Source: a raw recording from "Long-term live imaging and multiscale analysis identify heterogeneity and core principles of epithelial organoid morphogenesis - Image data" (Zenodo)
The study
The authors seed clusters of mouse pancreas or patient-derived human cholangiocarcinoma cells in matrix gel and image many organoids in parallel for up to seven days, to measure their behaviour at the level of single cells, individual organoids and whole cultures.

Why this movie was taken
It is one of many recordings collected to describe how untreated organoids behave over time; no treatments were compared. It shows adult mouse pancreas organoids (Rosa26-nTnG) in an FEP-foil cuvette, filmed by light-sheet microscopy (20x/1.0). Grey is nuclear tdTomato; cell outlines and lumen are unlabelled. There is one panel of 49 frames, 30 min apart, covering 24 h within about days 4-6 of culture; the exact start is unknown. Scale is about 1.02 µm per pixel. Medium was exchanged about every 48 h, at unknown times. The authors cropped the region and time window from a longer recording. Each frame is a maximum-intensity z-projection, so near and far walls and neighbouring objects overlap and depth is lost. Contrast is fixed and drift is not corrected.

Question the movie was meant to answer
What, if anything, changes in the size, shape and position of the organoids, and in the arrangement of their nuclei, over this day?

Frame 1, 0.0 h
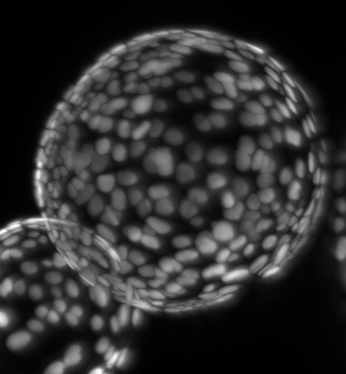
These are pancreas organoids, closed epithelial cysts grown from adult mouse cells in matrix gel. Cultures of this kind are typically duct-like: a polarised monolayer surrounds a lumen, with the basal side facing the gel. In related cysts, ion transport draws water into the lumen, so fluid pressure inflates the shell while tight junctions hold it closed and cell division adds area. Size therefore reflects a balance between secretion, leakage or rupture, wall tension and proliferation. The movie asks how that balance plays out over a day without treatment. Only nuclear tdTomato is visible, so lumen and cell borders must be inferred from where nuclei sit.

The large organoid is already well expanded and nearly spherical, as expected if luminal pressure is stretching its wall fairly evenly. Its nuclei are rounded or oval where the wall is seen face-on and thin, tangential slivers in a narrow rim at the edge, which fits a thin, stretched epithelium around a probable fluid-filled cavity. Spacing varies, with sparse patches and apparent clusters, though near and far walls are superimposed. A second cyst overlaps its lower flank with both outlines still distinct; they may be touching, or merely at different depths, and nothing here shows fusion. Part of a third lies at the opposite side.

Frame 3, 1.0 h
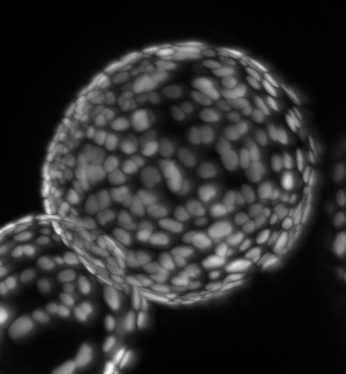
The large cyst has begun to deflate. For the first half hour its size holds, and then within a single 30 min interval its outline draws in from all sides, losing about 7% of its diameter. If it is roughly spherical, that is some 15-20% of its volume. Its neighbour on the far side barely moves, so this is not simply drift.

The nuclei sit closer together while the wall stays smooth and round, as expected if a stretched epithelium recoils elastically when luminal fluid escapes. Loss of cells could hardly remove volume this fast or this evenly. A brief leak, through a small tear or loosened junctions, is the likeliest cause; actomyosin contraction squeezing fluid out could contribute. No breach is visible.

The shell was already turning before it shrank: in the first half hour, at constant size, nuclei along its top and one flank slid about 5 µm anticlockwise. Other epithelial cysts rotate by collective crawling, a likely cause here. The lower cyst shifts slightly toward the shrinking one, perhaps pulled by contact or the relaxing gel, but both outlines remain separate.

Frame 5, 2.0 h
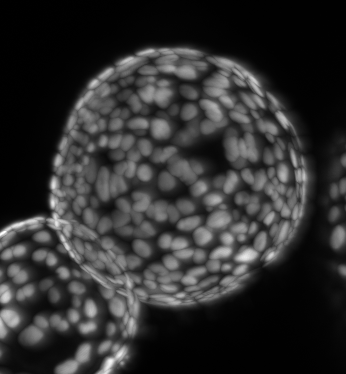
The large cyst loses another 4% or so of its diameter by 1.5 h and then holds its size, so the deflation lasted about an hour before stalling. If it is roughly spherical, over a quarter of its starting volume is gone. Stopping with the wall still round and smooth suggests that escape slowed as pressure and wall tension fell, or that junctions resealed; nuclei alone cannot separate these.

The lower cyst deflates abruptly too, about half an hour later. Between 1.0 and 1.5 h its exposed flank jumps inward by about 10 µm, while nuclei near its opposite side move toward the large cyst, those below move up, and all brighten and crowd together. Pulling by its neighbour or simple turning would not make nuclei converge from several sides. The flank moves back out by about half as much by 2.0 h. A shared cause, such as an osmotic change or a medium exchange, or fluid loss through contact, is possible but unproven.

Nuclei in the large cyst keep shifting after shrinkage stops, mostly the same way around the circumference, so the shell is probably still turning. Superimposed walls make the sparse patch beside its centre poor evidence of a tear.

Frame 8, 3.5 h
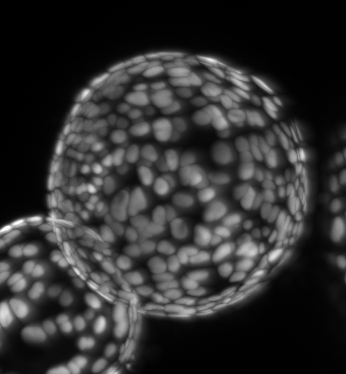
The large cyst has stopped deflating and begun slowly refilling. Its diameter recovers by roughly 2-3% by 3.0 h, then changes little. If it is near-spherical, that adds perhaps 6-8% of volume, still well short of what it lost. The wall must be holding fluid again, so secretion probably now exceeds leakage. This fits resealed junctions, though a shared osmotic recovery is not excluded. The lower cyst recovers as well: its exposed flank is back near its earlier position by about 3.0 h.

The lower cyst also appears to be rotating, clockwise in this view: nuclei nearest the large cyst move along the wall and away from the gel-facing top, those opposite move toward it, and the largest nucleus near the middle stays put, some travelling up to about 20 µm. Collective crawling on the matrix is a likely cause.

The large cyst turns the other way, its upper nuclei sliding some 15-30 µm anticlockwise, and a pair of big nuclei moves inward from the flank, again suggesting rolling or cell migration. Small, bright nuclei gather behind them; crowding, wall overlap or dying cells could explain these. The two outlines remain distinct.

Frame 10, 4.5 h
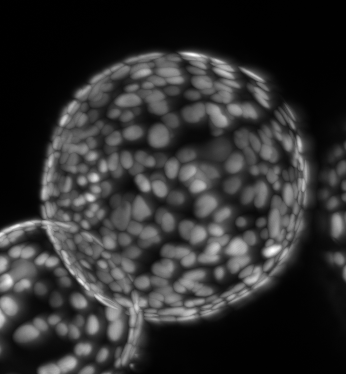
The large cyst keeps refilling at about the same modest pace: its diameter grows by another 2%, roughly 6% in volume if it is near-spherical. Its far side stays put while the wall facing its neighbour moves outward, yet both outlines remain distinct. This supports a wall that holds fluid again, with secretion outrunning leakage.

The shell also turns as it swells. Nuclei across the top and upper rim slide about 10-20 µm the same way around the circumference, while those on the flank by the lower cyst descend. Pure inflation would spread them radially, so collective migration or passive rolling is likely. In the lower cyst, most traceable nuclei now slide away from the large cyst beneath a nearly stationary outer edge, so my earlier in-plane rotation was too simple; it is probably rolling in depth.

One large round nucleus in the big cyst fades into a broader haze, and a similar haze appears in the lower cyst. Nuclear tdTomato would spread like this if the envelope broke down at mitosis, but no daughters are visible, and cell death or defocus remains possible.

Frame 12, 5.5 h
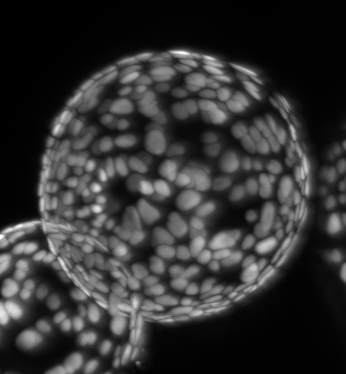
The large cyst is still refilling, but more slowly. It widens by about 2% and gains less in height, so secretion probably still exceeds leakage.

The haze in its upper wall resolves by 5.0 h into two small, dim nuclei lying side by side, which persist at 5.5 h. This favours mitosis over cell death: nuclear tdTomato spread when the envelope broke down and is now probably being reimported by two daughters. The haze in the lower cyst follows the same course: it lengthens at 5.0 h and is replaced by 5.5 h by two compact nuclei side by side, so a second probable division is under way, although moving neighbours leave some doubt about the pairing.

Both shells keep turning. In the large cyst's lower half, superimposed nuclei slide in opposite directions, as expected if near and far walls roll past each other. The lower cyst now shows an anticlockwise in-plane turn, so rolling in depth alone no longer explains it. The large cyst's rim turns the same way, so their facing walls slide oppositely. That argues against firm attachment or one simply dragging the other, and favours independent collective migration.

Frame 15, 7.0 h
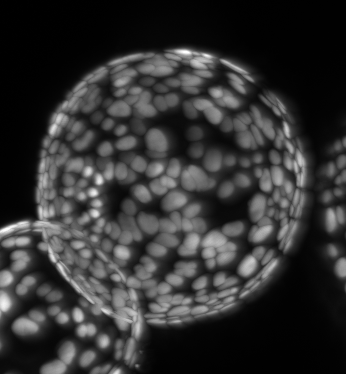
The large cyst has almost stopped refilling. Its width holds and its height gains only about 1%, so secretion and leakage are probably near balance, still below the starting size.

Cell movement continues without swelling, which separates the turning from inflation, but it has slowed: nuclei in the large cyst now cover roughly half the distance per hour that they did before 5 h. The two probable daughters and a pair higher up travel about 15-20 µm toward the same flank, while some nuclei projected among them hardly move. One wall is therefore sliding past the other, by collective crawling or shell rolling. The daughters stay intact and move slightly apart, strengthening the case for mitosis. The small, bright nuclei also persist without fragmenting, which favours crowding over death.

The lower cyst no longer shows a clear in-plane turn. Most of its traceable nuclei shift together by about 10 µm toward the gel-facing top and away from the large cyst, the largest climbing about 13 µm, so it is probably rolling about a tilted axis. Both rounded outlines cross unbroken rather than flattening against each other, suggesting overlap in depth, though oblique contact remains possible.

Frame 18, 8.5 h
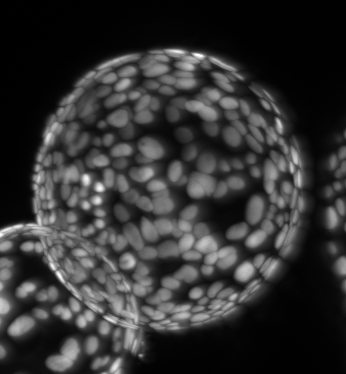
The large cyst is still refilling, so the balance I suggested at 7.0 h was only a slowdown. Its height grows by about 2% while its width barely changes, a modest volume gain if its unseen depth does not shrink. Secretion probably exceeds leakage slightly.

Both shells keep turning anticlockwise, though in the large cyst the motion is now carried by its upper wall and the flank nearest the lower cyst, while nuclei in the lower wall hardly advance. The small, bright nuclei descend that flank by roughly 10 µm without breaking up, and the probable daughters move 5-10 µm toward it. In the lower cyst, the largest nucleus stays almost in place as its long axis swings anticlockwise, while nuclei above and below it move in opposite directions. That fits a sheet turning around an axis near this cell, probably by collective crawling.

In the large cyst's lower wall, one bright, oval nucleus rounds up by 7.5 h, then develops a dark notch. Its nuclear tdTomato remains contained, so the envelope is probably intact. Early mitosis, nuclear infolding or early death could explain this.

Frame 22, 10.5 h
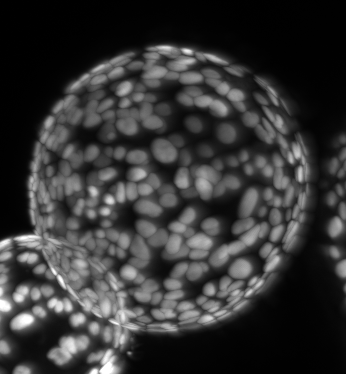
The lower cyst now deflates, abruptly. Most of the change falls between 10.0 and 10.5 h, when its top drops by about 10 µm and its exposed flank draws in by about 15 µm. Nuclei from its lower part move up as the top comes down, so this is shrinkage rather than drift or turning. Its nuclei also brighten, probably because recoiling cells are less stretched and their tdTomato is concentrated into a smaller projected area. As before, sudden fluid escape is likeliest, with no tear visible.

The large cyst does not follow: it has widened by about 3% and its turning slows further. That points to a local leak rather than a shared osmotic change or open fluid exchange. The third cyst shows no collapse of its visible rim, but nuclei there, after rolling one way since the start, back up by about 5 µm between 9.5 and 10.5 h, so a common mechanical disturbance is not excluded.

In the large cyst, the notched nucleus becomes smooth without dividing, favouring infolding. A long nucleus near the far flank disperses into haze by 9.0 h, and two compact nuclei lie side by side in its place by 10.5 h, a probable mitosis. A large round nucleus nearer the middle disperses at the same time and is replaced by one small, dim nucleus, its possible sister hidden behind neighbours.

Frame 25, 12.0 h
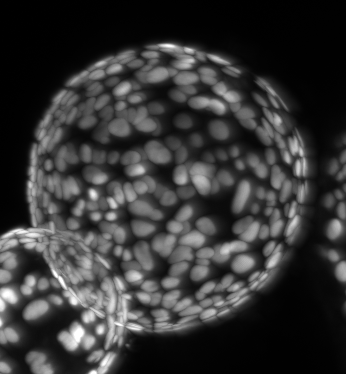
The lower cyst stays largely deflated and is now displaced toward the large one. Its top rises about 7 µm, but its lower flank draws inward too, and recognisable nuclei move up and toward the neighbour by 10-20 µm, about half of the upward shift occurring by 11.0 h. Refilling alone would push opposite walls apart, so relaxing gel or passive repositioning after fluid loss is more likely; partial refilling remains possible because most of the cyst is unseen. Slender nuclei form several parallel rows along its overlapping edge, consistent with a slack, crowded wall seen edge-on, though the neighbour adds layers.

Its largest nucleus dims without clear re-expansion, so tissue depth, not only cell recoil, may explain some of the earlier brightening. Nuclei near its top no longer move anticlockwise, suggesting a tilted roll or disrupted migration.

The large cyst has stopped gaining size, so secretion and leakage are probably near balance. Its anticlockwise turn has almost stalled: most nuclei move less than 10 µm in these 90 minutes, and those on the rim only 1-3 µm around the circumference. The small, bright nuclei persist, arguing against their fragmentation.

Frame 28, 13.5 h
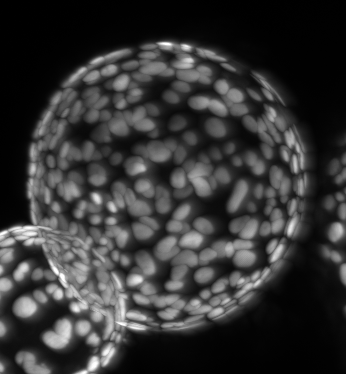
The lower cyst has resumed coherent turning after its collapse. Its traceable nuclei barely move until 12.5 h, then slide together away from the large cyst, the largest and a bright pair travelling about 15 µm, while the overlapping edge stays nearly still. Nuclei sliding beneath a steady outline fit a shell rolling in depth, so deflation probably paused or redirected the crawling I thought might be disrupted.

Refilling is not established: its top rises only about 3 µm, and its lower flank also shifts upward. Slender rows at the overlapping edge partly give way to oval, face-on nuclei, and the largest nucleus becomes rounder. The bright pair dims, mostly after 13.0 h. Slack wall may be flattening again, though rolling would also change nuclear angle and depth.

The large cyst holds its diameter, so secretion and leakage are probably near balance. Its turning stays slow: rim nuclei along the top and the far flank creep anticlockwise by only 2-8 µm, those in the lower wall by up to about 10 µm, and central ones hardly move, consistent with a nearly stalled turn about an axis close to the viewing direction.

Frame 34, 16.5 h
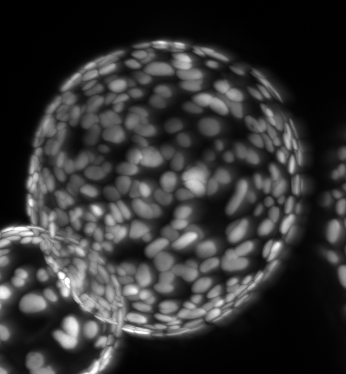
The large cyst is elongating rather than filling. Its lower wall descends about 5 µm and it becomes roughly 2% taller, but it narrows by a similar fraction and its projected area ends where it began, so secretion and leakage are probably still near balance. The shell no longer turns as one: nuclei on the flank nearest the lower cyst, including the small, bright ones, still intact, descend by about 10 µm, while those in the lower wall slide back toward the lower cyst, against the earlier turn. A sparse patch opens beside the lower cyst. Local stretching or sliding of superimposed walls could explain this; a tear need not.

The lower cyst stays deflated, its outline almost fixed, with no clear refilling six hours after collapse. Its middle nuclei reverse direction at about 14.0-14.5 h and move roughly 10 µm toward the large cyst, mostly by 15.5 h, while an upper pair descends. This suggests reoriented collective migration, partly anticlockwise, rather than the steady rolling I inferred. Its largest nucleus becomes oval again, so its earlier rounding was probably a change in viewing angle, not the wall flattening.

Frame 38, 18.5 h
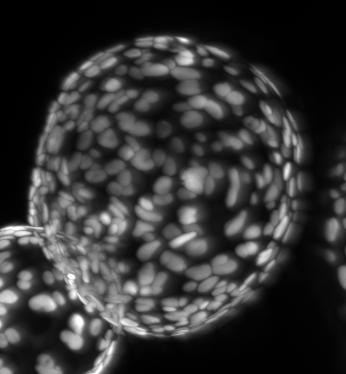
The large cyst is changing shape more than inflating. Its top rises about 4 µm, while its upper flank away from the third cyst flattens and draws inward by about 5 µm, leaving a blunt shoulder. Because width falls as height grows, further filling is not established. Even pressure alone would favour a rounder shell, so locally higher wall tension, unlabelled gel constraining that flank, or slight fluid loss is probably involved.

Cell movement continues: some nuclei in the upper wall and beside the third cyst shift anticlockwise by up to about 20 µm, though most move less than 10 µm. In the lower wall, neighbouring nuclei converge from both sides and the sparse patch narrows, which further weakens the case for a tear and fits cell rearrangement or sliding walls.

The lower cyst shows no refilling; its top stays fixed and its overlapping edge retracts slightly. Its nuclei slide together about 5-10 µm toward the large cyst, again suggesting rolling beneath the outline. The large cyst's facing wall moves inward and straightens, making direct contact more plausible than I suggested at 7.0 h, but still unproven.

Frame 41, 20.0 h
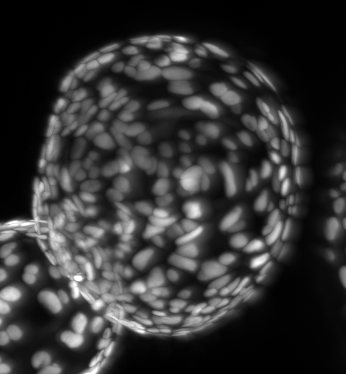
A cell in the large cyst's upper wall has probably entered mitosis. Its large, rounded nucleus loses its outline by 19.0 h, leaving a faint haze much broader than the nucleus, which drifts the way the shell turns, as expected if envelope breakdown releases nuclear tdTomato. The haze lasts to 20.0 h without visible daughters, so delayed division or death remains possible.

The large cyst is not filling: its height changes by 1% at most while its flattened flank draws in another 5-7 µm, so its projected area falls slightly. Its anticlockwise turn picks up a little, with upper nuclei sliding typically 5 µm and up to about 20 µm, and lower ones again cross from both sides.

The lower cyst moves up about 4 µm without clear refilling. Its largest nucleus swings clockwise as upper nuclei move toward the large cyst and a lower one edges away, so collective crawling has probably reversed. By 19.5 h its slender rim nuclei cross the large cyst's outline, which continues beyond them. That favours overlap in depth at this point, weakening my 18.5 h contact argument.

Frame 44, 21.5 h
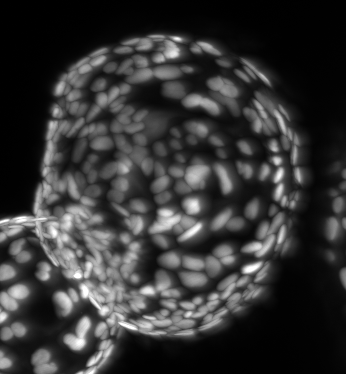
The large cyst is remodelling its wall, not filling. Its height and greatest width hold, but the shoulder above its flattened flank moves out about 5 µm while the lower flank draws in slightly, leaving a nearly straight face. Uneven wall tension or an unseen gel constraint could produce this.

Its upper nuclei still slide anticlockwise, typically 6 µm and a few almost 20 µm. In its lower region, one large nucleus moves about 20 µm toward the lower cyst while others nearby move away, so a sparse patch reopens beside a denser crowd. Shearing neighbours or sliding superimposed walls explain this better than a tear.

The haze drifts with the shell and becomes brighter and more compact, but no daughters appear. Lasting over two hours, it makes the ordinary mitosis I favoured less secure; delayed division, death or defocus remain possible.

In the lower cyst, upper nuclei move 10-13 µm toward the large cyst, lower ones much less, and the largest swings clockwise, supporting reversed collective migration. Its top rises about 4 µm without clear refilling.

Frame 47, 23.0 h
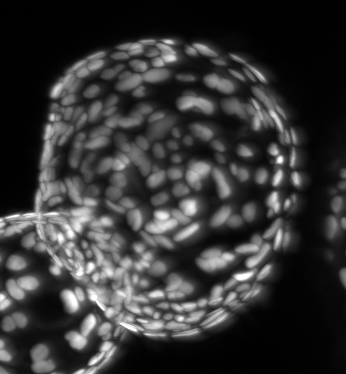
The lower cyst is still being carried toward the large one, and refilling is not established. Its top rises only another 2 µm or so while its visible lower flank edges outward by 1-3 µm, and nearly all its nuclei shift together toward the large cyst and the gel-facing top, the upper ones by 12-17 µm, the lowest by less. Its visible rim keeps about the same curvature, so repositioning and continued clockwise migration explain the change better than added fluid. Both rims cross and continue, again favouring overlap in depth.

The large cyst loses about 1% of its height as its top sinks roughly 4 µm, consistent with slight leakage or reshaping. In its upper region, a paired row slides up to about 20 µm anticlockwise while one large nucleus moves the opposite way; lower nuclei also part in opposite directions, moving the sparse patch. Near and far walls sliding past each other explains both.

The haze sharpens into one dim oval without daughters, so the mitosis proposed at 20.0 h now looks less likely. Failed division, or an envelope that ruptured and resealed so that one nucleus refilled with tdTomato, fits better.

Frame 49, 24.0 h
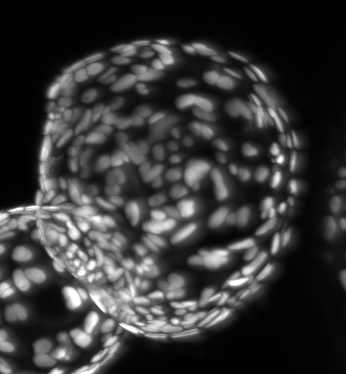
The lower cyst still shows no clear refilling. Its top rises another 4 µm while its lower flank holds, but nearly all its nuclei shift upward too, by 3-9 µm, so rolling or repositioning can account for most of this; any gain in its radius is about 1%. A bright, compact nucleus with surrounding haze appears by 24.0 h among its lower nuclei, in a place that was dark at 23.0 h. It may have migrated into view, or it may be dividing or dying. In the overlap between the cysts, small, bright nuclei now crowd together.

The large cyst keeps its height and width as its shoulder bulges out by about 7 µm. Its upper nuclei barely creep anticlockwise, those on the flank away from its neighbour now descend by a few micrometres and lower ones move up to 10 µm toward the lower cyst. Simple anticlockwise turning no longer fits; a tilted roll or regional crawling does. The dim oval stays single, further weakening mitosis.

Over the day, abrupt deflation contrasts with slow recovery. The large cyst ends with about 97% of its starting projected area, in a different shape, while cell migration, faster early than late, continues with or without size change. The two cysts never visibly fuse.

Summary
These cysts are probably closed, duct-like monolayers. Fluid secretion should inflate them, while leakage and wall tension oppose it. Because only nuclear tdTomato is labelled, lumen and junctions are inferred. The large cyst held its size until 0.5 h, then lost about 20% of its projected area in an hour. Its smooth, round wall and crowded nuclei favour fluid escape followed by elastic recoil. From about 2 h it refilled gradually, with pauses, regaining nearly all of that area by about 14 h. The lower cyst shrank abruptly at 1.0-1.5 h, recovered by about 3 h, then collapsed again between 10.0 and 10.5 h while its neighbour did not; later refilling is not established. Both shells turned, probably by collective cell crawling. The large one turned mostly anticlockwise, already before it deflated, and slowed about threefold by 10 h; the lower paused, then changed direction after collapse. From about 15 h the large cyst elongated, and one flank flattened. Three probable mitoses left paired nuclei, by 5.0 and 10.5 h in the large cyst and 5.5 h in the lower; a fourth is likely near 10 h. The haze seen from 19.0 h condensed into one dim nucleus.

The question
The movie answers this partly. Size changes clearly: compare 0.0 with 2.0 h for the large cyst and 10.0 with 10.5 h for the lower one. By 24.0 h the large cyst is narrower but taller than at the start, with about 97% of its starting projected area; unseen depth leaves its volume uncertain. Its shape goes from nearly round to shouldered and flat-sided (18.5-24.0 h). The top of the lower cyst shifts about 15 µm upward after 19 h, but uncorrected drift and cropping limit position measurements. Nuclei rearrange throughout and become denser around the overlap by 24.0 h. The outlines cross without visible fusion. Depth, contact and the cause of deflation remain unresolved.

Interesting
1. Deflation is abrupt, while the large cyst's recovery takes hours. Another untreated cyst from the same dataset also lost about 17% of its projected area in an hour and then refilled slowly. Junctional or wall failure followed by resealing could explain this. The first deflations fell within an hour of each other, so a shared trigger is possible; the collapse at 10.5 h spared the large cyst. A leak is likely but unseen. Luminal dextran with labelled ZO-1 and membranes would test it, and blocking CFTR, which carries anion secretion in pancreatic duct organoids [PMC10807165], would test whether secretion drives refilling.

2. Turning precedes deflation and continues without swelling, but it slows as the large cyst refills, and the lower cyst's motion pauses and reverses after collapse. Wall stretch may restrain crawling, and lost tension may reset its direction. Motion is certain; causality is tentative. Three-dimensional tracking after laser puncture, with Rac or Arp2/3 inhibition, would test it.

3. Small, bright nuclei persist in the large cyst, and by 24.0 h similar nuclei crowd the overlap, while sparser, larger ones occupy the opposite side. This could be regional compression, a distinct cell state or superimposed walls. Density in projection is clear; its cause and the cells' shared identity are uncertain. Unprojected stacks, membrane labels, DNA content, EdU and cleaved caspase-3 would separate these.

